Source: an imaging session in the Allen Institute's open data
# Most neurons in a patch of upper motor cortex go quiet just before a novice mouse licks

On its first day with a brain–computer interface, this mouse collected water on 84 of 90 trials, although the neuron that was supposed to earn the water showed no lasting rise in activity. The apparatus did most of the work. The session therefore shows the upper layers of motor cortex before any skill has formed, in an animal that waits, drinks and slowly loses interest.

The circuit was organised around the drink. A few tenths of a second before the tongue touched the spout, most of the imaged excitatory neurons went quiet. A scattered 12% then took over and carried three quarters of the bursting. The quieting came with the act of licking, with or without water, whereas some of the cells that took over responded only when water came. And as the mouse grew less eager, the quiet majority became more active between drinks.

## The circuit and the experiment

Layer 2/3 of primary motor cortex combines input from sensory cortex, frontal cortex and thalamus, and feeds the deeper neurons that command movement. Its excitatory cells fire sparsely and share a pool of inhibitory interneurons. Here 247 of them were imaged 120 µm below the surface, 58 times a second, in a water-restricted, head-fixed male mouse aged 20 weeks. They carried the calcium indicator GCaMP8s, concentrated in the cell body and expressed under control of the excitatory-cell promoter Camk2a. A "burst" below means a calcium transient at least five times the noise, which probably reflects several spikes. The median cell gave about two a minute.

One cell, the conditioned neuron, controlled a motorised spout. Each trial began with the spout withdrawing and a tone. Whenever the neuron's brightness exceeded a threshold, the spout stepped closer. If it completed 12 or 13 steps within 10 s, the next lick released water. After a drink, the next trial was held back until the neuron's signal had briefly stayed below threshold. The task lasted 18.5 minutes, with about a minute of rest recorded before and after. Five trials timed out, and on the last the spout arrived but the mouse never licked.

In published work with this task, mice raise the conditioned neuron's activity about twofold on average within 40 trials, while most neighbours change little (Daie et al., 2026, bioRxiv preprint). Unless a source is named, every number below comes from this one session. Shaded bands in the figures are standard errors across trials.

## Water that came almost free

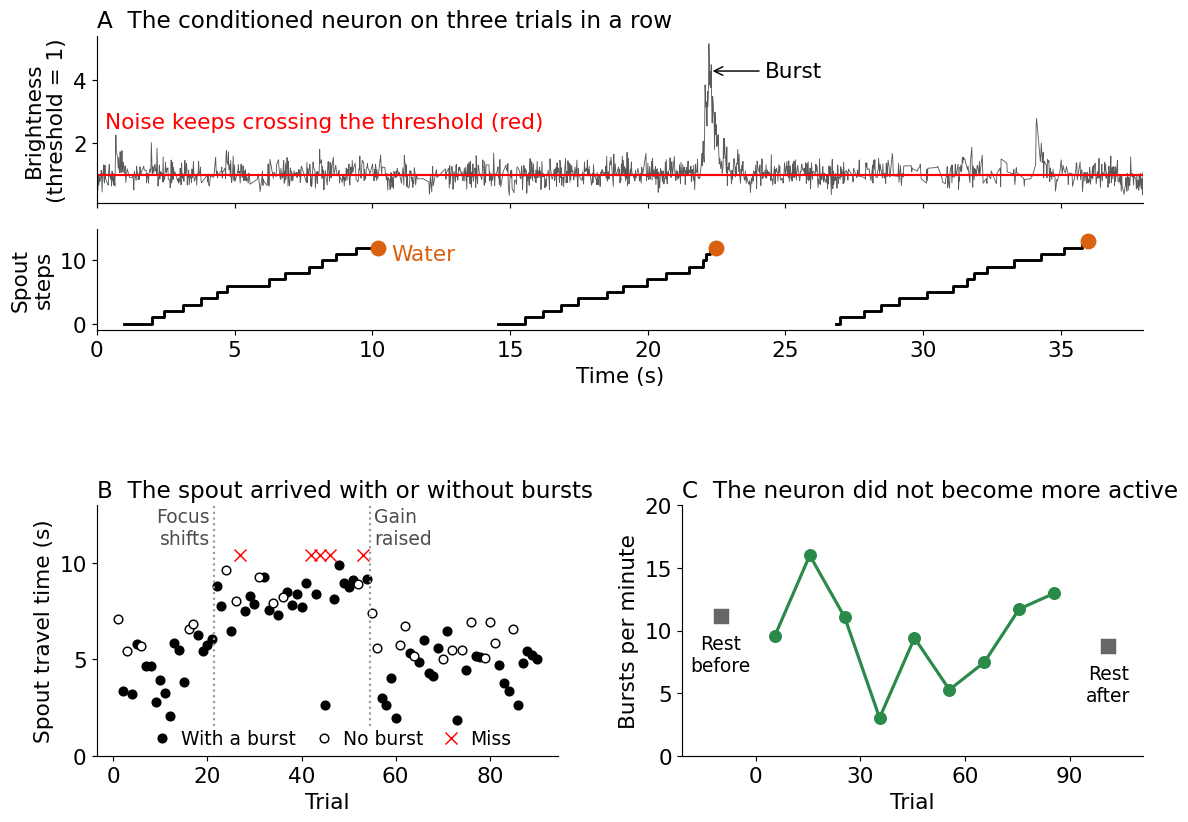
**1. The conditioned neuron moved the spout, but was rarely needed and did not learn.** Its bursts did work: they raised the spout's pace from 1.7 to 4.0 steps per second. But the threshold sat at the cell's resting brightness, so measurement noise crossed it in 54% of the images taken between bursts. Three quarters of all steps fell outside bursts, and these followed flickers lasting about 35 ms, too brief for a calcium transient. At that idle pace the spout would have arrived in about 4 to 9 s, depending on the stage of the session, and so usually within the time limit. Twenty-four of the 84 rewards came without any burst, or ten if much smaller transients are counted.

The neuron gave 12, 6 and 11 bursts a minute while the mouse waited in the three thirds of the session, against 11 at rest beforehand. Changes in performance followed the apparatus. The experimenter lowered the gain between brightness and spout speed twice in the first 19 trials. At trial 22 the focus apparently shifted and the cell dimmed by 8%. Median travel time, 4.3 s at the start, stretched to 8.3 s, and all five misses fell in this slow stretch. The neuron did not compensate. Travel shortened again when the gain was raised, from trial 55.

One possible reason is that reward said little about this cell. Only 19 of 84 rewards came within a second of the start of a burst, and silence was paid nearly as well. A learning rule that strengthens whatever preceded reward had little to work with. The threshold alone cannot be blamed, since Daie and colleagues also set it at resting brightness and their mice learned. The session does not show that the neuron was unable to learn.

## The handover at the lick

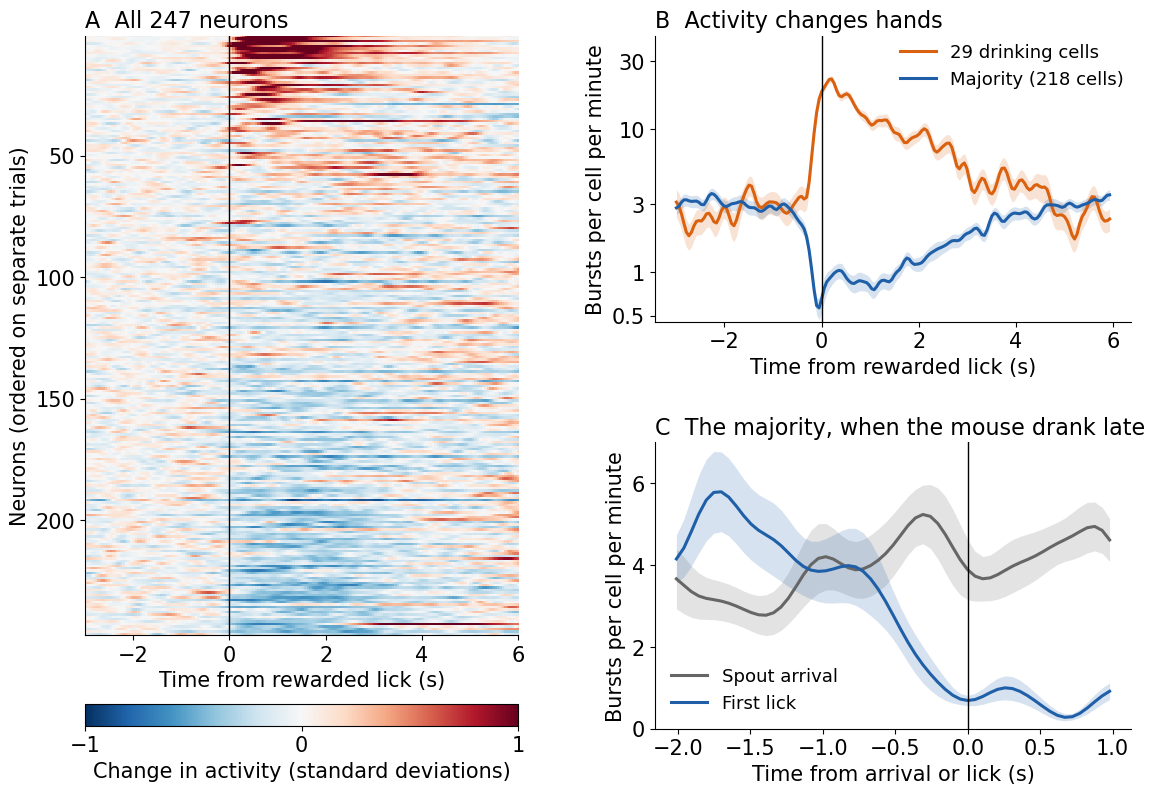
**2. Drinking transfers activity from the many to the few.** Compare waiting with drinking, taken as 0.2 s before to 2 s after the rewarded lick. Twenty-nine neurons (12%) burst more during drinking and 112 (45%) burst less, beyond what shifting their activity in time would give by chance. Counting less certain changes too, two thirds of all cells at least halved their rate. The 29 "drinking cells" rose from 2.5 to 13.3 bursts a minute. The other 218, called the majority here, fell from 3.0 to 0.9, a drop of 70%. The split was reproducible: all 27 excited and all 74 suppressed cells picked from alternate trials kept their sign on the remaining trials.

Weighted by burst size, the drinking cells' share of all bursting went from 12% to 74%. Averaged over the session, their gain roughly offset the majority's loss, but the circuit kept no fixed balance. Drinking raised the total by a quarter or more in the first third of the session and cut it by 40 to 50% in the last. The drinking cells were mixed among the others, no closer to one another than randomly chosen cells.

The conditioned neuron was firmly among the suppressed. It began no burst in any of the 84 drinking periods, where its waiting rate predicts about 30. The cell whose activity was meant to be reinforced fell quiet whenever the reinforcement arrived.

A plausible mechanism is shared inhibition, which only cells with strong mouth-related or reward-related input overcome. In the frontal motor area that controls the tongue, only 15% of lick-modulated pyramidal neurons are suppressed (Giordano et al., 2023, Journal of Neuroscience). Here 79% were, although that study used electrodes and sampled mostly deep layers. My guess is that this patch mainly serves another body part and is turned down while the mouth acts.

**3. The quieting precedes the lick and follows the mouse's own timing.** The majority's fall was half complete 0.37 s before tongue contact (95% interval 0.26 to 0.58 s). This lead grew from about 0.25 s in the first third of the session to 0.6 s in the last. Timed the same way, by the start of their bursts, the drinking cells as a group were halfway to their peak about 0.1 s before contact, though many joined only after it. They trail the majority by 0.2 to 0.3 s, and so seem to come too late to start the suppression, though they may sustain it.

On 14 trials, mostly late in the session, the mouse left the spout untouched for more than 1.5 s, which separates the chance to drink from the act. The spout's arrival did nothing to the majority: 4.5 bursts a minute in the second before and 4.3 in the second after. When the mouse finally licked, the rate dropped to 0.6, with the fall half complete about 0.5 s ahead of contact. Other outside events mattered little too. No neuron burst reliably at the tone, and none but the conditioned neuron was locked to the spout's steps. The majority did climb from 2.4 to 3.4 bursts a minute over the two seconds after the tone, but that rise was already under way before it. Daie and colleagues describe many tone-modulated neurons, so such responses may come with experience.

Two optical effects could mimic suppression, and both were present. Licking jolted the brain. However, the jolt began only about 0.1 s before contact and was largely over within a second, and cells that brighten and cells that dim with a change of focus were both suppressed, by 72% and 79%. Even nearly silent cells also dimmed by about 8% after each drink, probably because widening blood vessels absorb light, a known effect in such imaging (Yogesh et al., 2025, eLife). That dimming peaked 2 s after the lick, too late and too small to explain the loss of bursts. Large bursts, at ten times the noise, fell by 72% as well.

The timing suggests a signal from the circuits that prepare the lick, although only tongue contact was measured and the jaw or body may move earlier. In the tongue area, fast-spiking interneurons fire earlier than pyramidal cells before licking (Giordano et al., 2023), and similar cells could be recruited here. Withdrawal of excitatory input would look the same, and no interneurons were recorded.

## The act, the water and the aftermath

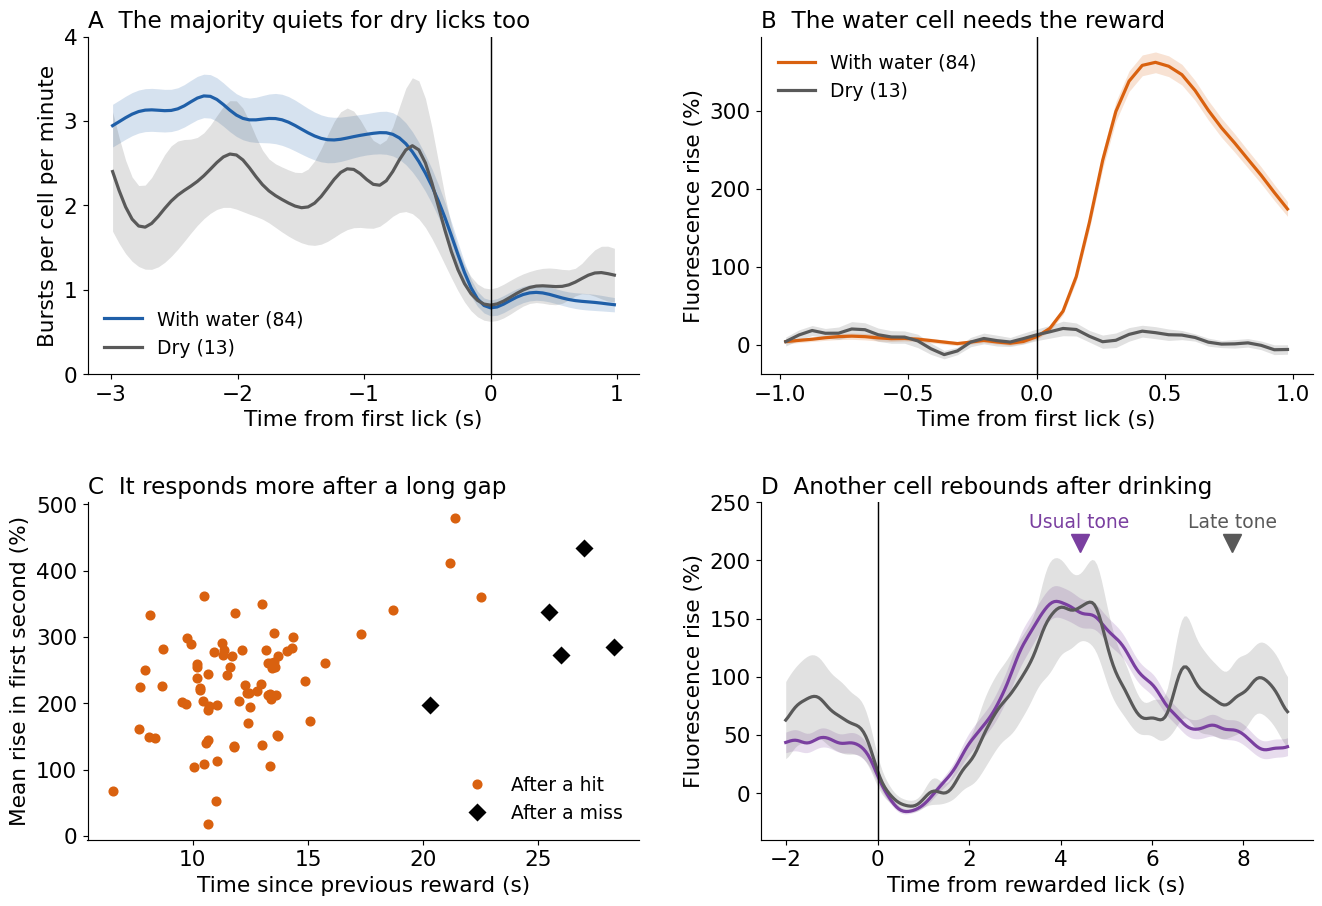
**4. Licking is enough to quiet the majority, but some drinking cells need the reward.** Thirteen times the mouse reached the spout before it had fully arrived and got nothing. These dry attempts had only one to three contacts. The majority still fell, from 2.2 to 1.0 bursts a minute, and did so on 11 of the 13. That is close to the 0.8 reached in the same period around a rewarded lick.

The drinking cells divided. Nine of the 29 responded significantly more to rewarded than to dry licks, and a few responded at least as strongly to dry ones. The strongest, called the water cell here, burst on 82 of 84 rewards. It burst on none of the 13 dry attempts and on none of nine occasions when the mouse returned to lick seconds after a drink. It reached half its response about 0.25 s after contact, and its fluorescence peaked some 360% above baseline before half a second had passed. It responded fully to the first reward of the session, so the response did not have to be built during the task.

The circuit thus seems to receive two signals: an early one announcing the action, and a later one reporting what the action produced. The later signal need not be reward in the abstract. Water on the tongue, the valve's click, swallowing and sustained licking all came together, and any of them could drive these cells.

**5. The water cell responds more after a long gap between drinks.** After the eight gaps longer than 20 s, its mean rise in the first second was 347%, against 222% after shorter gaps. The mouse did not lick more on those trials: 8.5 licks in two seconds against 8.7. Across all rewards, the cell's response correlated with the preceding gap at 0.40, allowing for lick count and slow trends through the session. The other drinking cells responded only about 10 to 20% more after long gaps, which is within chance.

The evidence is modest. It rests mostly on the eight long gaps, and among shorter gaps the correlation was only 0.23. Five of the long gaps followed a miss and gave responses of about 305%, too variable to be convincing alone. The other three, at about 415%, arose because the mouse dawdled, but they were also the last three rewards of the session, when its state had changed most. Recovery from adaptation, in the mouth or at synapses along the way, is the simplest explanation, though so few trials cannot separate it from surprise or arousal.

**6. The suppression outlasts the licking, and a few cells fire as it lifts.** The median run of licks lasted 0.9 s. The majority took about 3 s to recover halfway and about 5 s to recover fully. The next tone usually came 4.4 s after the reward, so trials began just as the circuit was emerging from the last one.

Seven neurons (3%) were unusually active 2 to 4 s after the reward. The most striking was shut off by licking and then overshot, peaking near 4 s at about three times its earlier signal. It looks like a cell preparing for the next trial. The tone did not cause the peak: on nine trials when the conditioned neuron's signal held the tone back to a median of 7.8 s, the cell still rose on schedule and peaked at 4.4 s. Its activity before the tone was also low after four of the five misses, when there had been no drink.

Release from inhibition, or a movement that follows drinking, could explain this. Either would fit the cell's tendency to switch on later when licking went on longer (correlation 0.36). Its peak was no higher in the last third of the session than in the first, but it stood out more, because the cell's signal before the drink fell by about 70%. Daie and colleagues found that learning-related changes in connectivity concentrate in neurons active between reward and the next trial. Whether such neurons start out as rebound cells is an open guess.

## As the mouse loses interest

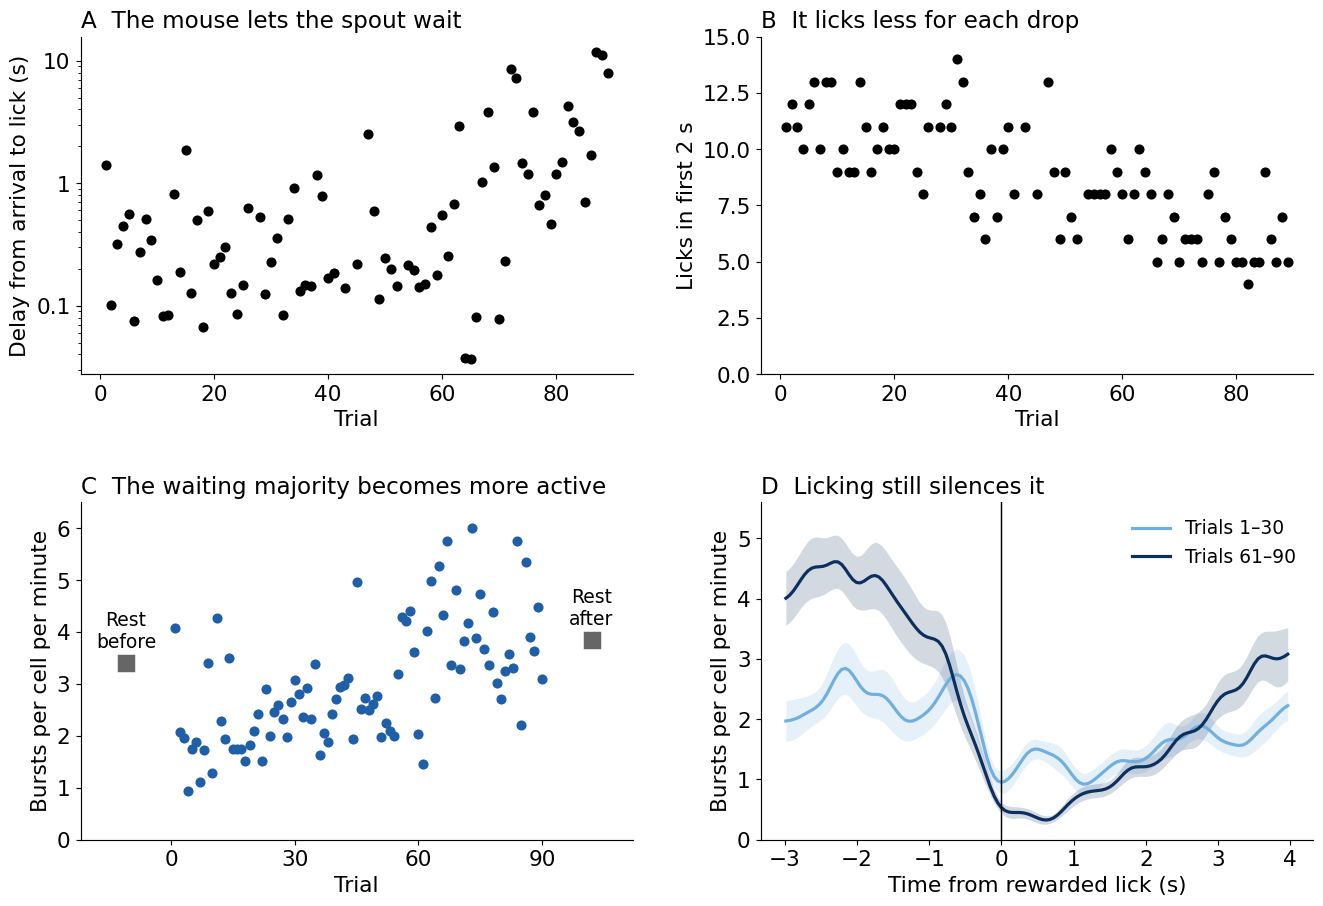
**7. The majority becomes more active as eagerness fades.** Between the first and last 30 trials, the median delay from spout arrival to lick grew from 0.25 to 1.4 s, once reaching almost 12 s. Licks in the two seconds after each drop fell from 11 to 6. The mouse was probably becoming sated.

Over the same period the majority's waiting activity rose from 2.2 to 3.9 bursts a minute, and 176 of the 218 cells increased. This could be mistaken for recruitment by learning. But the same cells gave 3.4 bursts a minute at rest before the task and 3.8 afterwards. A minute of rest is a rough yardstick, but by it the eager mouse's cortex ran a fifth to a third below its resting level, and the late activity was no more than that of the rest that followed.

Drifting focus does not explain the rise. Early and late trials with matching focus gave 2.2 and 4.3 bursts a minute. Nor does fidgeting seem to, since moments without brain movement gave 2.7 early and 4.4 late. The rise also held more than 7 s after any reward. Two observations argue for caution, however. Activity began to step up around trial 55, when the gain was raised and several trials before the long delays appeared, although a similarly fast spout at the start of the session had no such effect. And beyond the shared trend, activity on single trials did not predict how long the mouse would wait. The link to motivation is a slow one at best.

The division of labour survived this change of state. Licking still quieted the majority late in the session, to 0.7 bursts a minute against 1.2 early on. Of the 29 drinking cells, 23 still preferred drinking in the last third, although the group's drinking rate fell from 14.7 to 11.2. The water cell did not fade at all. Finer detail was less stable. Cells' preferences for drinking over waiting correlated at 0.96 between alternate trials, but at 0.65 between the first and last thirds.

Engagement is known to lower spontaneous firing elsewhere, for example in most auditory cortex neurons when rats start their own trials (Carcea et al., 2017, Nature Communications). My guess is that readiness to lick applies a weak, steady version of the suppression that each lick applies strongly, and that satiety releases it. Pupil size and limb movement were not available, so general arousal remains an equally good account.

## What this means for learning

Before this mouse had acquired any control, this patch of its motor cortex already had a strong routine: quiet before the lick, a few cells active through the drink, and a slow recovery lasting into the next trial. The conditioned neuron sat on the suppressed side of that routine. If this holds in other animals, a thirsty novice's most natural response to an approaching spout, getting ready to lick, would turn down the very cell that brings the spout closer. Learning would then have to overcome that tendency as well as single out the right neuron. One session in one mouse can only suggest this, and here noise moved the spout so readily that the circuit hardly had to try.

